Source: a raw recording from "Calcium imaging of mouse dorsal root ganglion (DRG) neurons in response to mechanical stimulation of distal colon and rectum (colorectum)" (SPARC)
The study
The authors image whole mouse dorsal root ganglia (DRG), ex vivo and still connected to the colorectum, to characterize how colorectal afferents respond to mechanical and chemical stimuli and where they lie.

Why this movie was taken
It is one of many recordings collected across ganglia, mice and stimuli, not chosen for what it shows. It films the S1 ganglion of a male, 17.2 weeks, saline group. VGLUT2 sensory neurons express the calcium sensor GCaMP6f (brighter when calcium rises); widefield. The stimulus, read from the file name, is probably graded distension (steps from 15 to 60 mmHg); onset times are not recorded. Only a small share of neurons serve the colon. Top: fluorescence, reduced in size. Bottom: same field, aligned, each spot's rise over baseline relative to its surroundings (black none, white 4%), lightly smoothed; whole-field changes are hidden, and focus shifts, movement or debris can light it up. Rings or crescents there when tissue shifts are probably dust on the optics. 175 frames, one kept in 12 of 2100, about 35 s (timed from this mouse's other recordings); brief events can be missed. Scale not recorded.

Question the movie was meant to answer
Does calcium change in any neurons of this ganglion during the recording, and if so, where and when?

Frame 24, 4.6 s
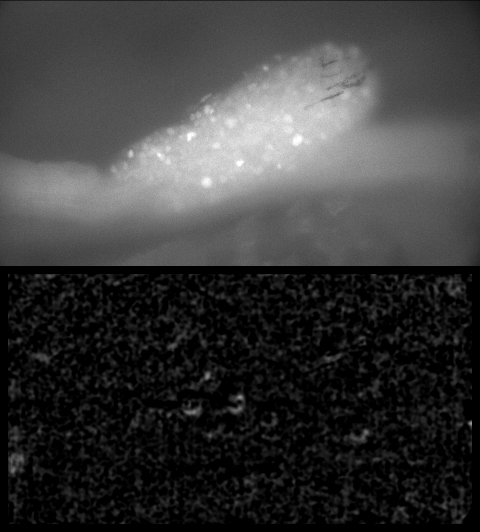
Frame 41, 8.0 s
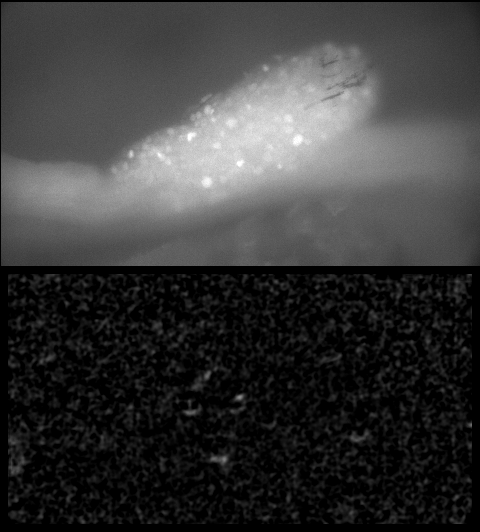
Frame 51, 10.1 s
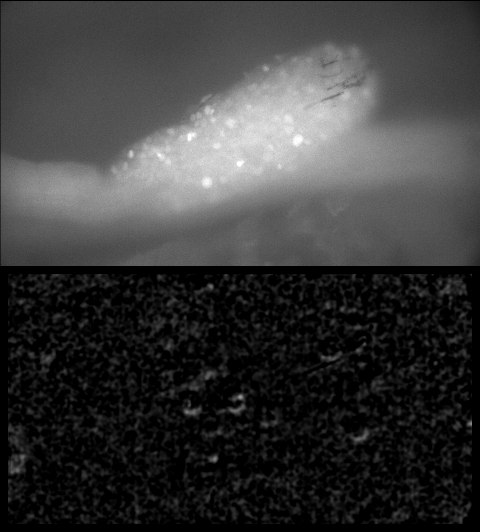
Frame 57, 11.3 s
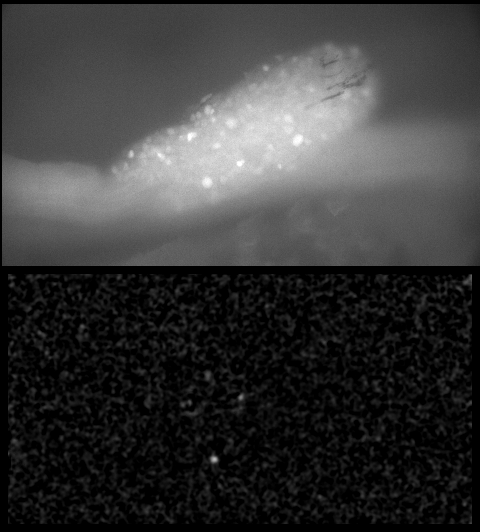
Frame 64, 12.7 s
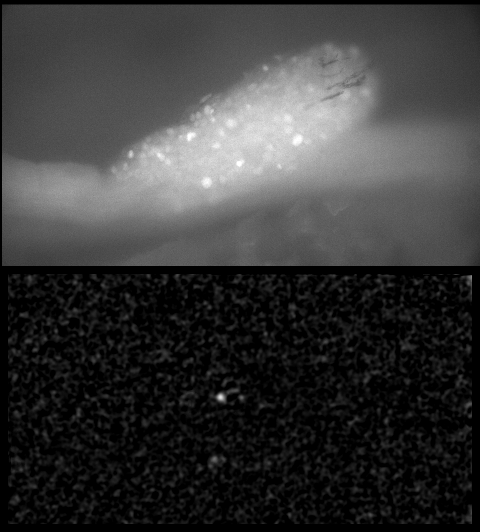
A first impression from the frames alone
The ganglion moves in a repeating, growing step pattern that may be the missing distension clock. The notes treat each tissue jump as a separate artefact, but together the jumps form a schedule. The tissue moves at about 11.1 s and returns at 16.1 s, moves at 17.7 and returns at 22.7, then moves at 24.1 and returns at 29.0. That gives three holds of about 5 s, separated by about 1.5 s, with onsets about 6.5 s apart. A weaker first hold probably runs from about 4.6-4.8 s to 9.6 s, when the crescents are fainter before sharpening again. The holds grow: the crescents weaken in the first, nearly vanish with slight reversal in the second, reverse in the third, and are strongest in the opposite direction in the fourth, with the widest alignment border. Four growing holds would suit graded distension tugging the attached nerve, for example at 15, 30, 45 and 60 mmHg. The link to pressure is inference. If it holds, the summary's claim that firing cannot be tied to the stimulus needs revising.

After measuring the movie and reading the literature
Ganglion shifts mark four graded pressure steps
In three of four pressure recordings examined, the sensory ganglion moves in four 5-second steps of increasing size that match the colon pressures the authors describe, so its movement can probably stand in for the missing record of when each pressure was applied.

No pressure log exists and the full-rate frames were not available, so the decisive tests could not be run. One thoracic distension recording also failed to show the pattern clearly.

Filling the colon pulls on its nerves, and a ganglion kept attached to them should move with each filling. The first reader proposed that the tissue jumps here form such a schedule. Measurement supports this in three of four distension movies.

I rebuilt the ganglion's raw position from the alignment border and remaining tissue shift. It is still for about 4.5 s, then moves up and left four times, holding near 2.1, 5.1, 6.8 and 8.8 panel pixels. Four 5-s holds every 6.5 s explain 96% of the movement; no phase-randomised trace exceeded 77%. Growth remains when each hold is compared with its own flanking gaps. Dust on the optics confirms holds 2 to 4, hold 1 only roughly. Alignment, averaging or keeping one frame in 12 is unlikely to create this, because these signals agree and other movies repeat it; decimation limits edge timing to 0.2 s.

The same ganglion's other distension recording (0.97) and another mouse's L5 ganglion (0.96) repeat it. The T13 ganglion moves about a pixel, barely beats chance and does not grow. Two flow movies show no growing steps and one block fits them as well or better, though one just passed its chance limit on the four-step fit, with its largest step first.

This laboratory's paper gives the likely cause: 15, 30, 45 and 60 mmHg in 5-s steps, and ganglion movement usually over 30 micrometres, with a caption describing shifts in every frame of a distension protocol. I could not see that figure. The cause here, and which hold is which pressure, are inferred. The paper says 50 frames per second and the record 60; 5.0-s holds favour 60 (inference).

The schedule lets firing be placed. The brightest site is quiet through the first hold and crosses threshold at 11.7 s, about 0.5 s into the second, and at 11.5 s in the other recording. If the order is as stated, its threshold lies between 15 and 30 mmHg, from one site in two runs. Against simple pressure coding, it weakens at higher steps, fires in the main movie's second and third gaps, and at hold four is silent there but fires briefly in the other recording. Focus held in the main movie (local sharpness 97%), so adaptation is more likely there; in the other it fell to 88%. A second site is active before any step.

The motion and protocol are already published in PMC7991386. What remains new is practical: recovering missing onset times.

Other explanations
(1) Registration, display or decimation artefact: border, residual shift and (holds 2-4) dust agree, and two separately prepared movies repeat the schedule; hold 1 lacks a firm dust check. About 1%.
(2) Spontaneous contractions: unlikely to give 5-s holds at 6.5 s period in two mice with different onsets (4.4-4.6 s and 1.5 s). About 1-2%; may explain the 7.0 s shift.
(3) Stage or focus actuation: should not grow over four holds or be absent from flow files; the paper focuses without perturbing the sample. But sharpness does change with the holds, to 98.5% in the main movie and 89.7% in Lyr1_2 at hold 4, so some out-of-plane motion or blur accompanies them. About 1%.
(4) Equal pressures with progressive loosening: hold size grows even against flanking gaps in 3 of 3 clear movies, which baseline drift alone cannot give, but growing compliance could. About 3%.

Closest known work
PMC7991386 (opened in passages): nearest. Same lab, preparation and protocol; reports distension-evoked ganglion motion, plots shift per frame (Fig 3C caption), states the 5-s steps. It differs in treating motion as nuisance. Left as new: only the use of the shift to recover missing onset times in these files.
PMC6513768 (opened in passages): earlier work, same four 5-s steps; says optical recording needs ganglion movement of no more than a few microns. No timing use seen in those passages.
PMC9518861 (not opened, search result only): motion correction in two-channel neural imaging; no stimulus clock in the abstract opening shown.

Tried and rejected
- Intensity-based border width gave a false ramp in the flow files, from brightness at the top of the field; replaced with a thresholded border.
- The 3-frame edge test was too noisy in flow and T13; replaced by boxcar fits and nulls.
- Boxcar R2 alone as a discriminator: rejected as insufficient, because one flow file just passes its null maximum. One-block fits and flanking-gap amplitudes were added.
- Focus loss as the reason for the cell's silence at hold 4: local sharpness was 96.6% in the main movie, so unlikely there; 88.5% in Lyr1_2, so possible there.
- Dust autocorrelation failed for hold 1 in Lyr1_2.
- Micrometres not given: recorded pixel size does not fit the file.
- Two searches for tissue motion used as a stimulus clock found none; weak evidence of absence.
- Checks failed on code errors and were rerun.

